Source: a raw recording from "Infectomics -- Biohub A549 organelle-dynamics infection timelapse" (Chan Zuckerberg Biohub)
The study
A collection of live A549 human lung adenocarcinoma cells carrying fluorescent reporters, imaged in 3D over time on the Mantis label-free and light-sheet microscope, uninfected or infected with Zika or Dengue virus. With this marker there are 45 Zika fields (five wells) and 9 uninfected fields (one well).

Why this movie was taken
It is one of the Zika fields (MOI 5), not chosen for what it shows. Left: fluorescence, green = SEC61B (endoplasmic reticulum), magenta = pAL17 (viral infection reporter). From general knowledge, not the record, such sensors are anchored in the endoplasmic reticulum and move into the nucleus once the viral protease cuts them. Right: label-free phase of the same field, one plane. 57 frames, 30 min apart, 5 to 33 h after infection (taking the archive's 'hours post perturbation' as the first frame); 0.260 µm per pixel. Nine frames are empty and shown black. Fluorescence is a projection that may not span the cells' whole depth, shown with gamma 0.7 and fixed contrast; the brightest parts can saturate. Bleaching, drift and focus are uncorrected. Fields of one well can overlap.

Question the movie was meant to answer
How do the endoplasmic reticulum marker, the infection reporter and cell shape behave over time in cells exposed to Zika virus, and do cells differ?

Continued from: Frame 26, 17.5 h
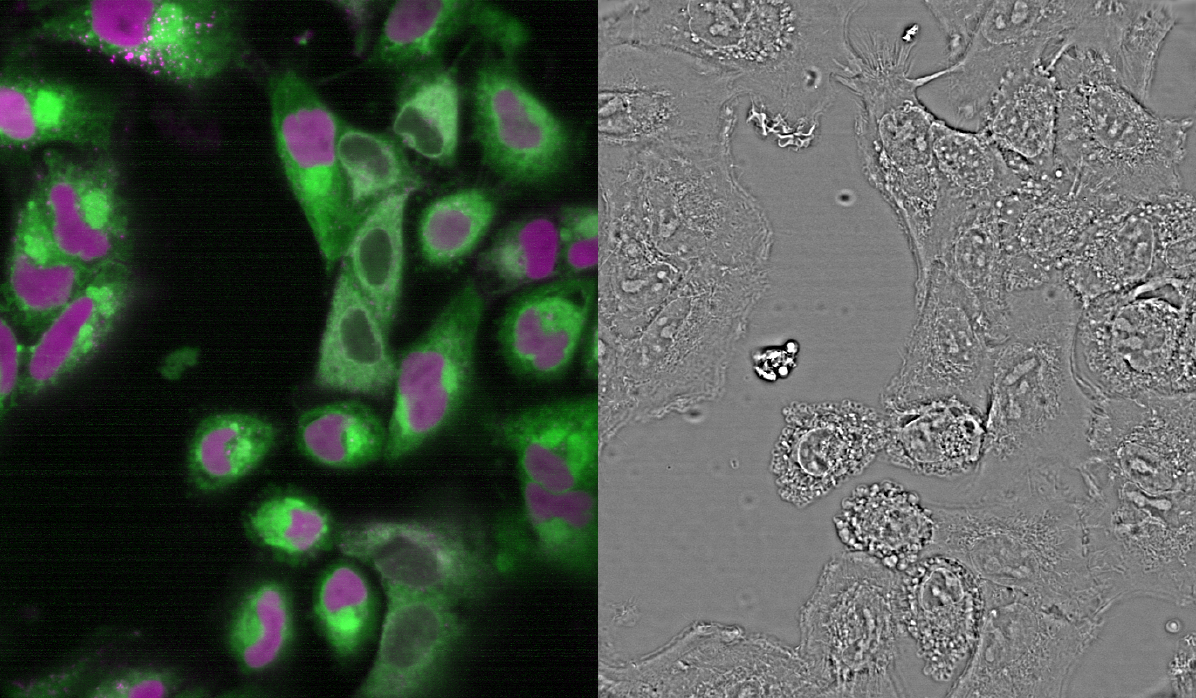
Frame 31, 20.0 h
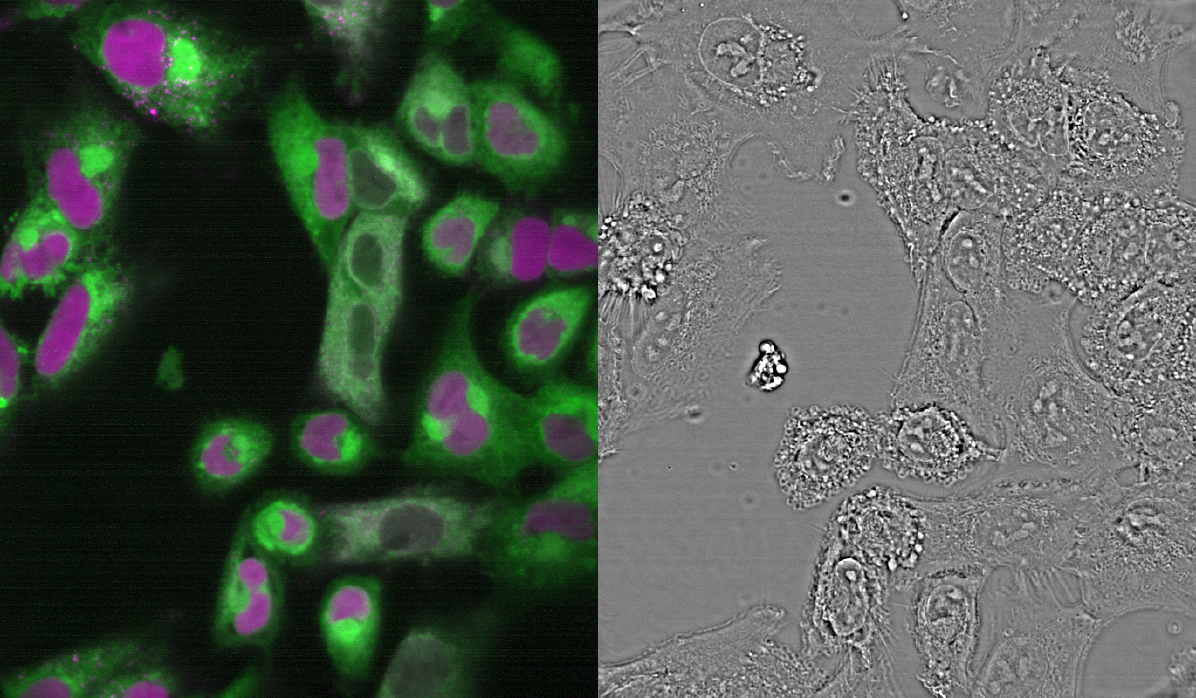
The infected state now brings sudden contraction in one cell. In the left-edge group, a cell with a pAL17-rich nucleus stays flat until 19.5 h, then within half an hour pulls in, leaves retraction fibres and covers itself in large blebs, while its nucleus becomes smaller and misshapen. pAL17 still fills that enclosed nucleus, which argues against mitosis. Actomyosin contraction is the likely driver, perhaps early in virus-induced death, but detachment or lysis is not seen.

Blebbing alone does not predict death: a lower-cluster cell swells with blebs around 18.5–19.0 h and is smoother and more elongated by 20.0 h. Its persistently blebbed neighbour gathers its ER into a ring around the nucleus. In the spread cell beside them, ER pushes into the nucleus until it is almost pinched into two lobes.

ER remodelling also advances in the cell beside the isolated daughters, which has spread out since 15 h and whose dense SEC61B masses now indent the nucleus from both sides. One daughter of the 17.5 h division develops a lobed nucleus beside condensing ER with slightly more pAL17, possibly early infection. The central pair from the 16.0 h division keep dim nuclei and diffuse ER, and no cell clearly divides.

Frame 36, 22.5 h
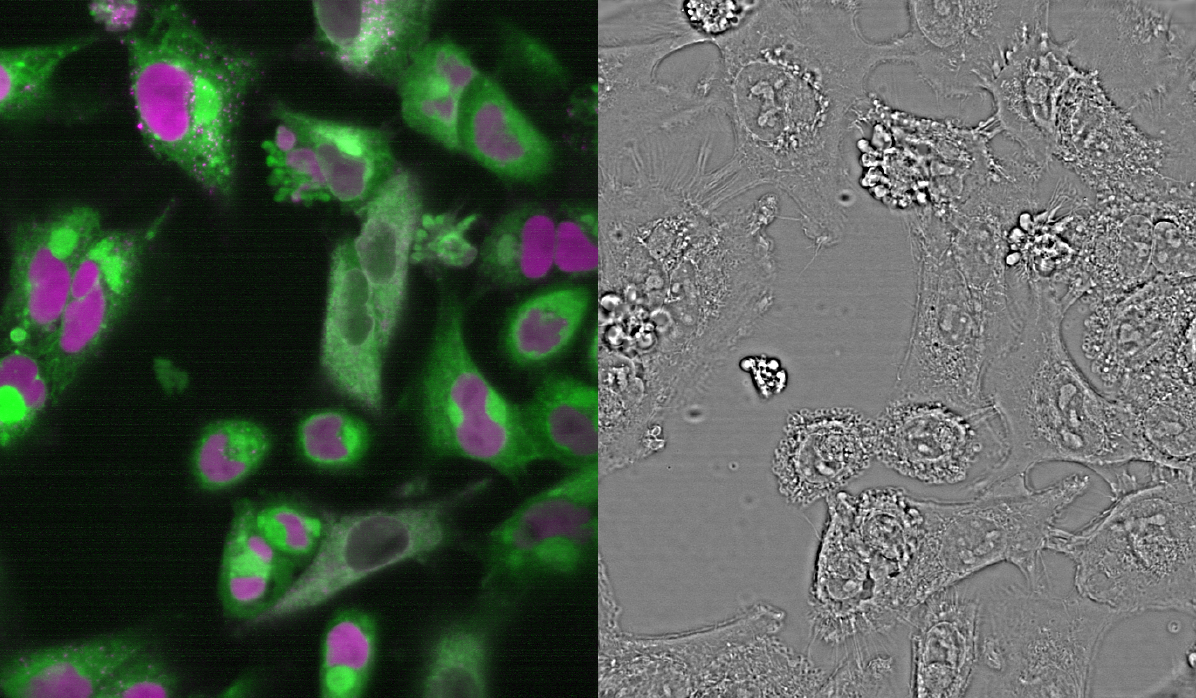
Infection-positive cells are now dying, with collapse taking about half an hour. The contracted left-edge cell becomes a small blebbed ball by 20.5 h, loses most of its nuclear pAL17 by 21.0 h and then breaks into fragments, confirming the death I suspected. A right-hand cell, born at 11.5 h, follows: flat at 21.0 h, shrunken and blebbed with pAL17 still in its nucleus at 21.5 h, without that signal at 22.0 h.

The upper central cell shows a prelude: its nucleus narrows and pAL17 fades while it is still spread, vacuoles open at its tips by 22.0 h, and by 22.5 h it is blebbed with pAL17 in separate pieces. This resembles apoptosis with nuclear breakup and leakage, though Zika also causes vacuolating, paraptosis-like death in other work (PMC6971992), and no death marker is present. The cell pressed against it, a daughter of the 17.5 h division, keeps an intact nucleus that has gained pAL17 beside a dense ER mass, so this cell probably turned positive only hours after dividing.

The cells brightest in nuclear pAL17, at the upper left and right edge, stay attached, so reporter level does not predict when death comes. The central pair keep dim nuclei and diffuse ER, and no cell clearly divides.

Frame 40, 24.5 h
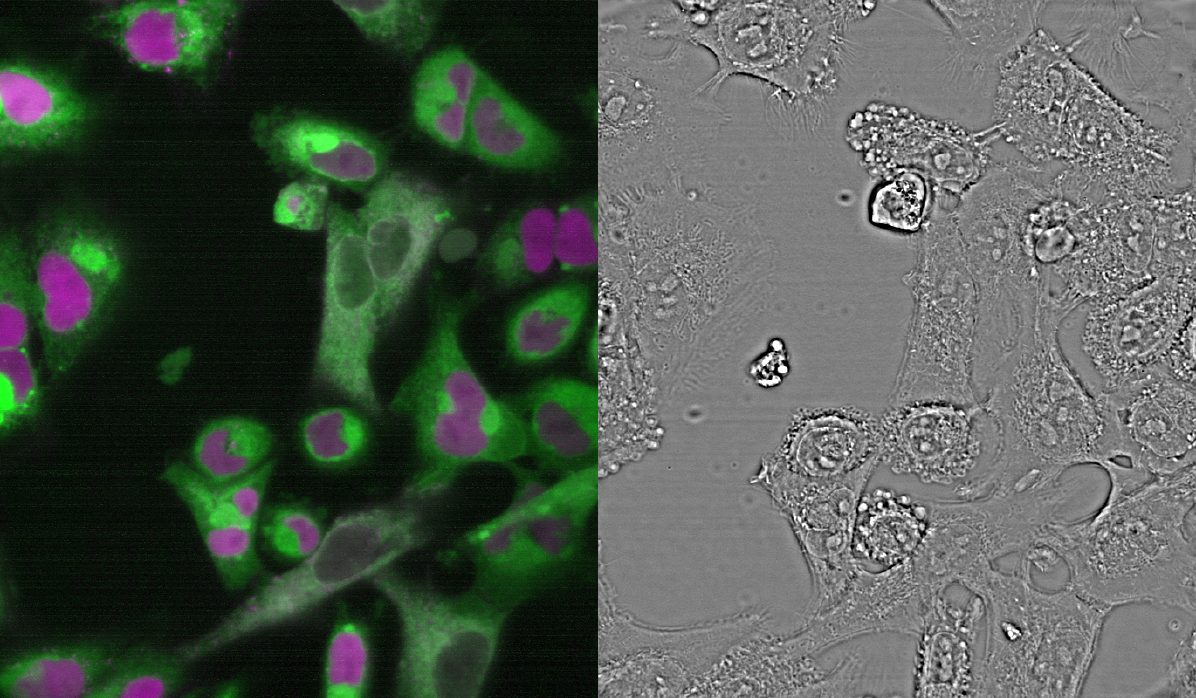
Death now goes beyond blebbing, and the corpses end differently. The dying upper central cell shrinks to a blebbed ball by 23.0 h, keeping one small pAL17-positive core, then loses its blebs to become a smooth, angular remnant. The right-hand corpse stays blebbed until about 23.5 h. Within the next half hour it loses almost all its SEC61B, and a smooth ovoid, weakly and evenly filled with both markers, takes its place; by 24.5 h phase shows this ovoid as a clear swollen blister. That fits swelling and membrane rupture, probably secondary necrosis, though no permeability dye confirms it. The cell pressed against the upper corpse separates and survives, with dense ER against its nucleus and blebs appearing on one side by 24.5 h.

Nuclear lobing need not mean fragmentation: a left-edge cell's two-part nucleus becomes one bean-shaped nucleus by 23.5 h. In the lower cluster, the spread cell with the two-lobed nucleus extends into a triangle, while the round cell beside it blebs more heavily.

Cells with dim nuclei keep diffuse ER and spread; one below the cluster elongates markedly. None clearly divides.

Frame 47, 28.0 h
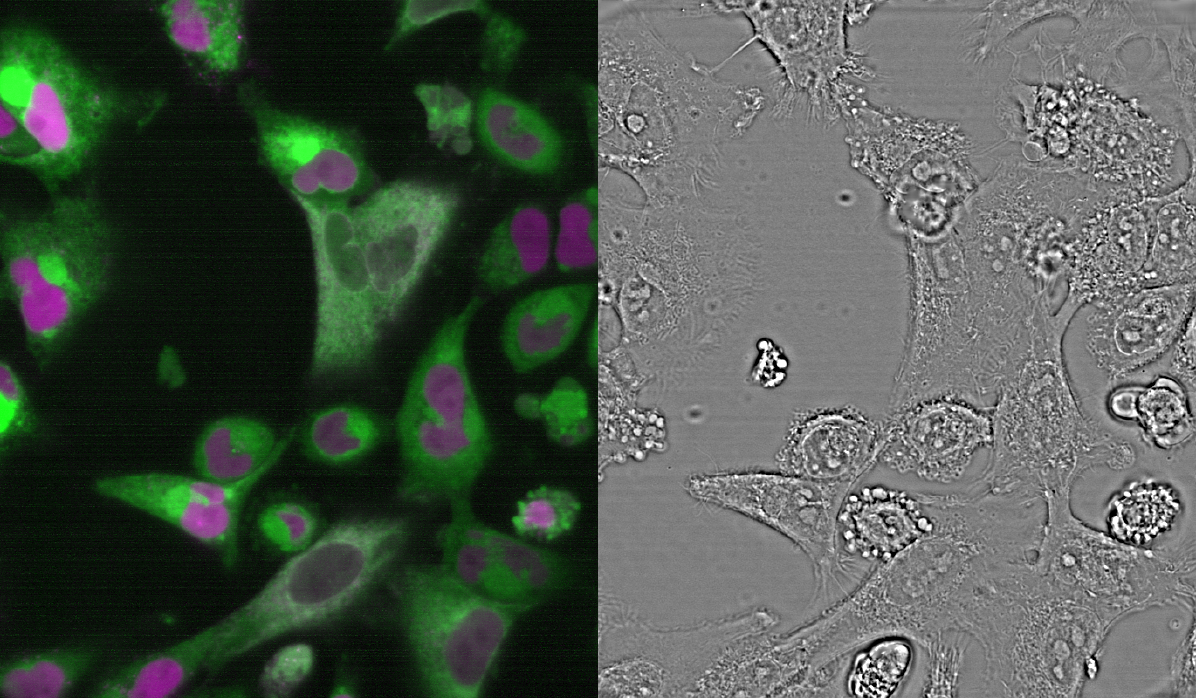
Cell death accelerates among infection-positive cells. One of the upper-right pair, a daughter of the 17.5 h division, keeps its lobed nucleus until 26.5 h, but by 27.0 h it is a blebbed corpse without nuclear pAL17, while its partner survives. Two lower-right cells also contract and bleb, one at 26.0 h and the other by 27.0 h. The first has lost nuclear pAL17 by 26.5 h and carries a large clear blister by 28.0 h, suggesting membrane failure; the second, still blebbed, keeps a small pAL17 core. A round corpse without a pAL17-filled nucleus also comes into view at the bottom edge. Similar routes are thus reached at different times.

The older corpses lose SEC61B: the pale ovoid has gone by about 25.0 h, as expected after rupture, and the angular remnant by 26.5 h. A round body persists in phase over its neighbour's nucleus, perhaps the ruptured remnant or an engulfed corpse.

A lower spread cell, dim at 24.5 h, gains nuclear pAL17 while still attached, probably late-starting protease activity. The central pair and elongated lower cell remain pAL17-poor with diffuse ER. The heavily blebbed cluster cell still survives, so blebbing can be prolonged.

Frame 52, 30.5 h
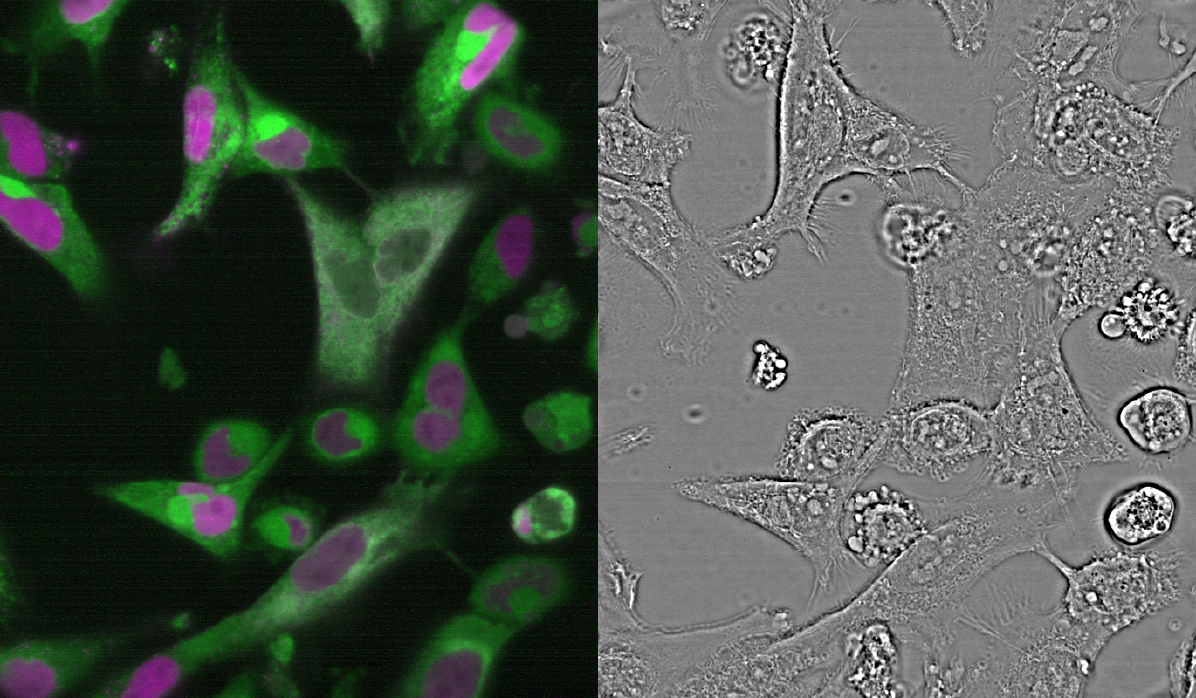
Late infection keeps recruiting cells, but positive cells do not all decline together. The elongated lower cell, still pAL17-poor at 28.0 h, gains nuclear signal progressively from about 29.0 h while spread, nearly doubling by 30.5 h. Its SEC61B stays diffuse, so probable protease activity here precedes visible ER condensation. The central pair remain dim.

Several positive cells still move. One from the upper edge extends a long process and brings its pAL17-rich nucleus along; its neighbour loses its knobbly margin and respreads despite dense ER. As that neighbour moves off, the round body over its nucleus stays behind, so it was probably an external remnant, not an engulfed corpse.

Death continues. The round right-edge cell lifts and rounds at 29.0 h, shrinks and blebs by 29.5 h, loses nuclear pAL17 and bears a blister by 30.5 h. Above it, the farther of two cells with adjoining pAL17-rich nuclei contracts suddenly between 30.0 and 30.5 h, while its partner stays attached. The blebbed lower-right corpse becomes smooth by 29.0 h, its pAL17 core pushed to one edge. The bottom-edge corpse loses most SEC61B within half an hour, probably by rupture.

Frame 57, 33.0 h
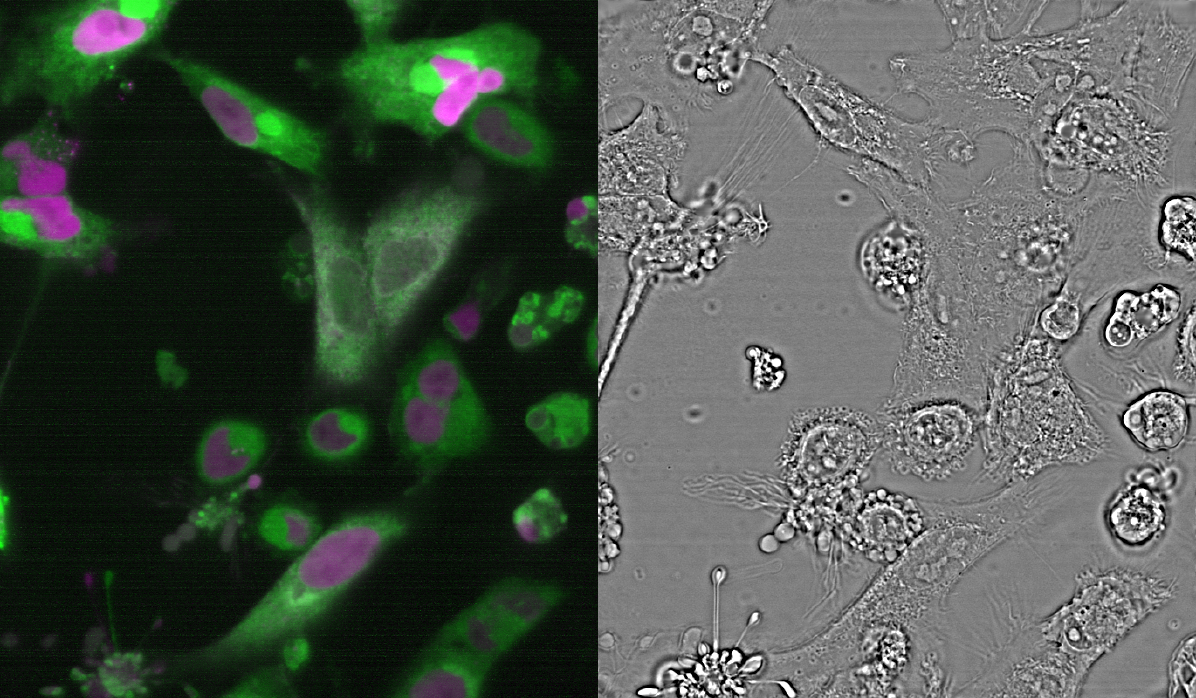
Several infection-positive cells die late and abruptly, including some that looked healthy half an hour earlier. In the lower-cluster triangular cell, whose nucleus had long been two-lobed, the pAL17-filled lobes become flattened and displaced around dense ER by 32.0 h, and by 32.5 h only blebbed fragments and retraction fibres remain. Its bottom-edge neighbour rounds at 32.0 h with its nucleus still pAL17-rich, loses that signal by 32.5 h and throws out long, bulb-tipped protrusions by 33.0 h, resembling apoptotic disassembly. The right-hand cell whose nucleus was pAL17-rich from the start also shrinks to a small body between 32.5 and 33.0 h, so it outlived many cells that turned positive later.

The upper migrating cell keeps elongating until about 32.0 h, then apparently recoils onto the left-edge group, where a blebbed mass trails a taut process; movement therefore does not guarantee survival.

The upper-right cell spreads as its pAL17-rich nucleus becomes deeply lobed around dense ER, so lobing again occurs without collapse. The elongated lower cell gains more nuclear pAL17, now about three times its 28.0 h level, and shortens. The central pair remain dim, with diffuse ER, so infection probably progresses unevenly or misses some cells.

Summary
Zika builds its replication sites on the ER of these A549 cells. SEC61B marks that membrane, and pAL17 should enter the nucleus after viral protease cleavage. From 5 to about 11.5 h the cells mainly grow and divide: most nuclei stay pAL17-poor, ER networks are mostly diffuse, and daughters rebuild nuclei and respread. From about 10.5 h SEC61B condenses beside a few nuclei, and around 12 h several cells also gain nuclear pAL17. By 15 h most cells show this state, which fits protease activity and ER remodelling starting at staggered times. Large vacuoles appear in two sister cells and disappear by about 16 h. The last clear divisions, at 16.0 and 17.5 h, occur in pAL17-poor cells; both daughters of the second later turn positive. From 20 h, positive cells contract, bleb and lose nuclear pAL17, often within an hour or two. Some corpses then form blisters and lose SEC61B, probably by membrane rupture. Deaths continue to 33 h, while other positive cells stay attached and the central pair stays pAL17-poor.

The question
The movie answers partly. It shows clearly that cells differ: nuclear pAL17 rises and SEC61B condenses in most cells between 9.5 and 15.0 h, while at 24.5 h a central pair and an elongated lower cell still have dim nuclei and diffuse ER. By 33.0 h the elongated cell has turned positive and the pair has not. Shape ranges from spreading and migration to prolonged blebbing and fragmentation (20.0–33.0 h). Two uninfected fields of the same experiment support a viral cause: their cells still divide after 30 h and cover more of the field (about 26 to 76% and 45 to 90%, against 44 to 38% here), without the field-wide rise in strongly pAL17-filled nuclei (1 to 15 here by 15 h) or the widespread compact ER masses. All come from one well, and no viral stain identifies infected cells. A few nuclei are pAL17-rich from 5.0 h here and in uninfected cells, and some such cells divide, so nuclear level alone does not prove cleavage; a rise over time is better evidence.

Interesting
1. The central pair, born at 16.0 h, stays pAL17-poor among positive cells to 33 h, whereas both daughters born beside it at 17.5 h turn positive within about five hours. The pair may have escaped infection, restricted the virus or responded to interferon, which strongly limits Zika in A549 cells (PMC7290589), but a poorly responding sensor is possible. The difference is clear, its cause unknown. Staining the same cells for NS3, viral RNA and an interferon-induced protein would separate these.

2. The elongated lower cell gains nuclear pAL17 from about 29 h, roughly threefold by 33 h, while its ER stays diffuse, whereas the isolated daughters condensed ER from about 10.5 h, as or before nuclear pAL17 rose. With a similar sensor, nuclear signal and perinuclear ER rise together in dengue infection (PMC9640912). The order may therefore vary between cells, moderately likely from so few. Shorter intervals, a protease inhibitor and an uncleavable sensor would test it; correlative electron microscopy would show whether the dense ER contains replication sites.

3. A lower-cluster cell blebs from about 10.5 h and remains attached at 33 h, while others fragment within hours. Blebbing may reflect sustained cortical contraction rather than commitment to death; in A549 cells one-sided clustering of Zika replication vesicles and ER delays death pathways (PMC13288479), and this cell's ER is gathered beside its nucleus. Its survival is clear, the mechanism a guess. Caspase and permeability dyes, with myosin or caspase inhibitors, would test it.

